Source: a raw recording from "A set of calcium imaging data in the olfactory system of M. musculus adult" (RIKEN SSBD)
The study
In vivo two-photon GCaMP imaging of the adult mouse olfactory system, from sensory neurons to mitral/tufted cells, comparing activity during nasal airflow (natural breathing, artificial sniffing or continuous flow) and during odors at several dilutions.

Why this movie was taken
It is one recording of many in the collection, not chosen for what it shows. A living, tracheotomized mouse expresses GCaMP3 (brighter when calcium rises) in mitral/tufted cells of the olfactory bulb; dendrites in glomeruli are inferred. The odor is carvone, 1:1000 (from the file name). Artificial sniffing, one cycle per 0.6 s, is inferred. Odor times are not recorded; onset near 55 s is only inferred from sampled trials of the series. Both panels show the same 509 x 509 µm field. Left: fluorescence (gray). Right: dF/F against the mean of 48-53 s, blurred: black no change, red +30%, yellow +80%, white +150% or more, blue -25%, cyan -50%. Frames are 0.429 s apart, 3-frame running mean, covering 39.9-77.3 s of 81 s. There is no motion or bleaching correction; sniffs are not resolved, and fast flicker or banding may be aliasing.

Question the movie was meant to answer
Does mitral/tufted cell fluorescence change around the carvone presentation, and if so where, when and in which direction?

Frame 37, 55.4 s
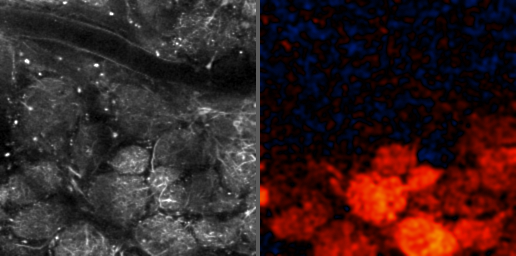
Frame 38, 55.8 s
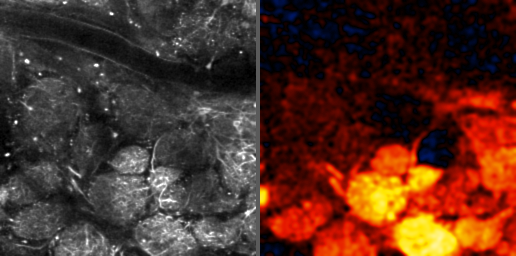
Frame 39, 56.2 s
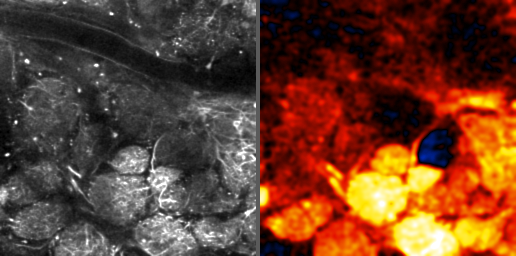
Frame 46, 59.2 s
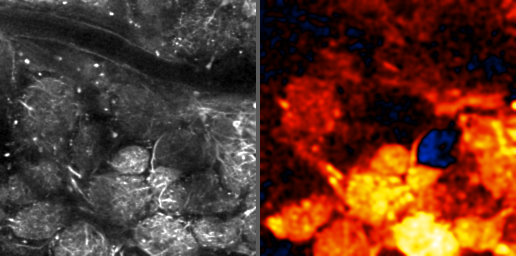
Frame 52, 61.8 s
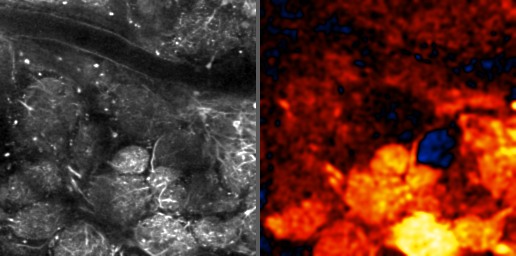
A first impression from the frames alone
One tuft is suppressed as a sharply bounded unit for the whole odor, starting in the same frame as its neighbours' excitation. Frames: the tuft is slightly low at 55.4 s, fills its outline at about 8-10% low by 56.2 s, and stays low to 67.8 s while its neighbours fade by half or more. The first dip shows no resolvable delay after excitation, although at 55.4 s it was still within flicker. Light spilling from active neighbours would raise its signal, so the true loss may be larger. Inference: a loss that neither lags nor tracks its neighbours' output does not suggest inhibition graded by their activity. Carvone reducing this glomerulus's own tonic receptor drive, or inhibition from a source that does not adapt, fits better. Suppressed mitral/tufted glomeruli are known; the weak coupling to neighbour strength deserves a test.

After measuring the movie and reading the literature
Carvone quiets one glomerulus while its neighbors fire
In three of three trials in one mouse, carvone dimmed one small compartment of the olfactory bulb and roughly halved its sniff-by-sniff pulsing while the compartments around it mostly brightened; the cause was not tested.

Mitral and tufted cells gather the input of one receptor type inside one glomerulus. In this tracheotomized mouse, air is drawn through the nose about every 0.6 s even without odor (inferred). Why does one glomerulus dim during carvone while the tissue around it mostly brightens?

What these movies cannot settle comes first. They contain no sensory-axon or glutamate signal, no drug, no other dilution and no other odor, so the cause is untested. All statements below concern one tuft in three trials of one field.

The dimming is real: -15%, -16% and -19%, against pre-odor excursions of at most about -3%, with a mask drawn on one movie and applied unchanged to the other two. No tissue patch elsewhere falls comparably; the few other negative patches lie on the large vessel. Drift is 0.2 pixel or less and the trials are not copies. Averaged over trials, the dip starts in frame 37, when neighbors rise. Afterward the tuft rebounds about 10%.

The 3-frame mean has not fully erased the sniff, which aliases to 0.66 Hz. In matched windows its amplitude in the tuft falls from about 6 to 3 counts in all three trials, without overlap, while a small excited neighbor's rises. Averaging has the same gain in each window, so it does not explain opposite changes. The fall survives every surround-light correction tried. Amplitude after odor tends to exceed the starting value, but overlapping ranges and similar rises elsewhere leave that unproven.

The reader argued that the dip neither lags nor tracks its neighbors. Frame time hides lags under about half a second. The whole tuft is nearly constant (late/early 0.88-0.94), but its deep core follows the ring weakly in the direction graded inhibition predicts, in all three trials. Any spill of neighbor light, which the reader also invokes, would hide a larger early loss. A calcium floor would flatten the trough too. Constancy cannot separate the mechanisms.

Loss of excitatory drive is the better bet, about 55%, resting mainly on published imaging in which suppressed mitral/tufted calcium was nearly always matched by suppressed glutamate (PMC8059884). Interglomerular inhibition remains open at about a third; another study found suppression growing with excitation (PMC11908152).

The likely source paper could not be read. Suppressed glomeruli and the lost-input explanation are already in print. What may be left is the halving of a sniff-locked signal in this tuft, testable in fast strips and receptor-axon recordings.

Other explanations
1. Interglomerular inhibition of M/T cells, graded by neighbor activity (about 33%). FOR: suppression scales with excitation across M/T glomeruli in PMC11908152; core slope on ring negative in 3/3, and assumed surround light of 0.1-0.3 takes the whole-tuft late/early ratio to 0.85-0.70. AGAINST: whole-tuft slope is about 0 (0.018, 0.005, 0.012); the adjacent quiet glomerulus is not suppressed, though it has little resting signal to lose (0.8-1.5 counts).

2. Calcium floor (modifies either cause). GCaMP3 near its floor would look constant even if inhibition faded. FOR: flat trough; with a surround correction of 0.5 the residual sniff line is only 0.5-0.6 counts. AGAINST: uncorrected, about 3 counts remain, and 3.7-4.5 in the core. Undecided.

3. Inhibition from a non-adapting source, centrifugal or local (about 10%). Not excluded; one-glomerulus restriction makes a diffuse source less natural.

4. Motion, focus, hemodynamics, display or averaging (about 2%). The 3-frame mean blurs onset and passes only about 19% of the sniff amplitude, but the same gain applies to all windows, and neighbors' lines rise while this one falls. A change in pump rate would move all tufts together. Averaging cannot make a negative mean. The 8-bit excerpt limits precision only.

5. Spilled light: cannot create the dip. Its size is unknown: a dark gap among excited glomeruli rose 17-20 counts early and 9 late, but fits inside the tuft showed no positive spill gradient except at one scale.

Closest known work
Nearest: PMC8059884 (opened). Glutamate and M/T calcium imaged together; suppressed M/T calcium was nearly always accompanied by suppressed glutamate, with little evidence for lateral or feedforward inhibition. It offers OSN adaptation, receptor-level inhibition and reduced external tufted drive as causes. Same: suppressed M/T tuft and the reader's conclusion. Left as new here: only that one carvone-suppressed tuft had a sniff-locked signal that halved during odor; the passages read did not show that, but the paper was not read whole.

PMC11908152 (opened): purely suppressed M/T glomeruli; suppression scales with excitation across concentrations (18 of 27 preparation-odor pairs significant). Leans toward the rival.

PMC6597857 (opened): artificial inhalation; suppression rare at low rate, detection depends on baseline activity; cites Economo et al. 2016 (not read) for more at 2 Hz.

PMC7335155 (opened): odor antagonism in OSNs; passages read concern mixtures.

PMC13116878 (opened): glomerulus-specific basal activity partly driven by airflow, awake mice.

PMC6367436 and PMC7378796 (not opened; abstract openings only): scarce lateral inhibition; respiration locking.

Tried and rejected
Drift, saturation, copied trials: rejected. Constancy as proof of decoupling: not upheld, since the core's slope on the ring is negative in 3/3 and corrections shrink the ratio. Overshoot of sniff-locked amplitude after odor as a finding: downgraded. Matched-window means are higher in 3/3, but ranges overlap pre-odor in two of three trials (main, Carvone_4); 28/188, 36/208 and 41/188 patches outside the tuft also exceed 1.15 times pre; the post window is short, and its peak frequency ran to the search edge (0.72) in two trials, where gain correction is unreliable. Correlating depth with neighbors across trials: n=3 at one dilution, uninformative. Spatial spill fit: coefficients negative or scale-dependent, no estimate offered. Single-trial onset: noise SD about 0.10. Full silencing: undecided, depends on surround light. A last search on odor suppression of sniff-locked baseline was refused for quota, so 'not in print' is not claimed.

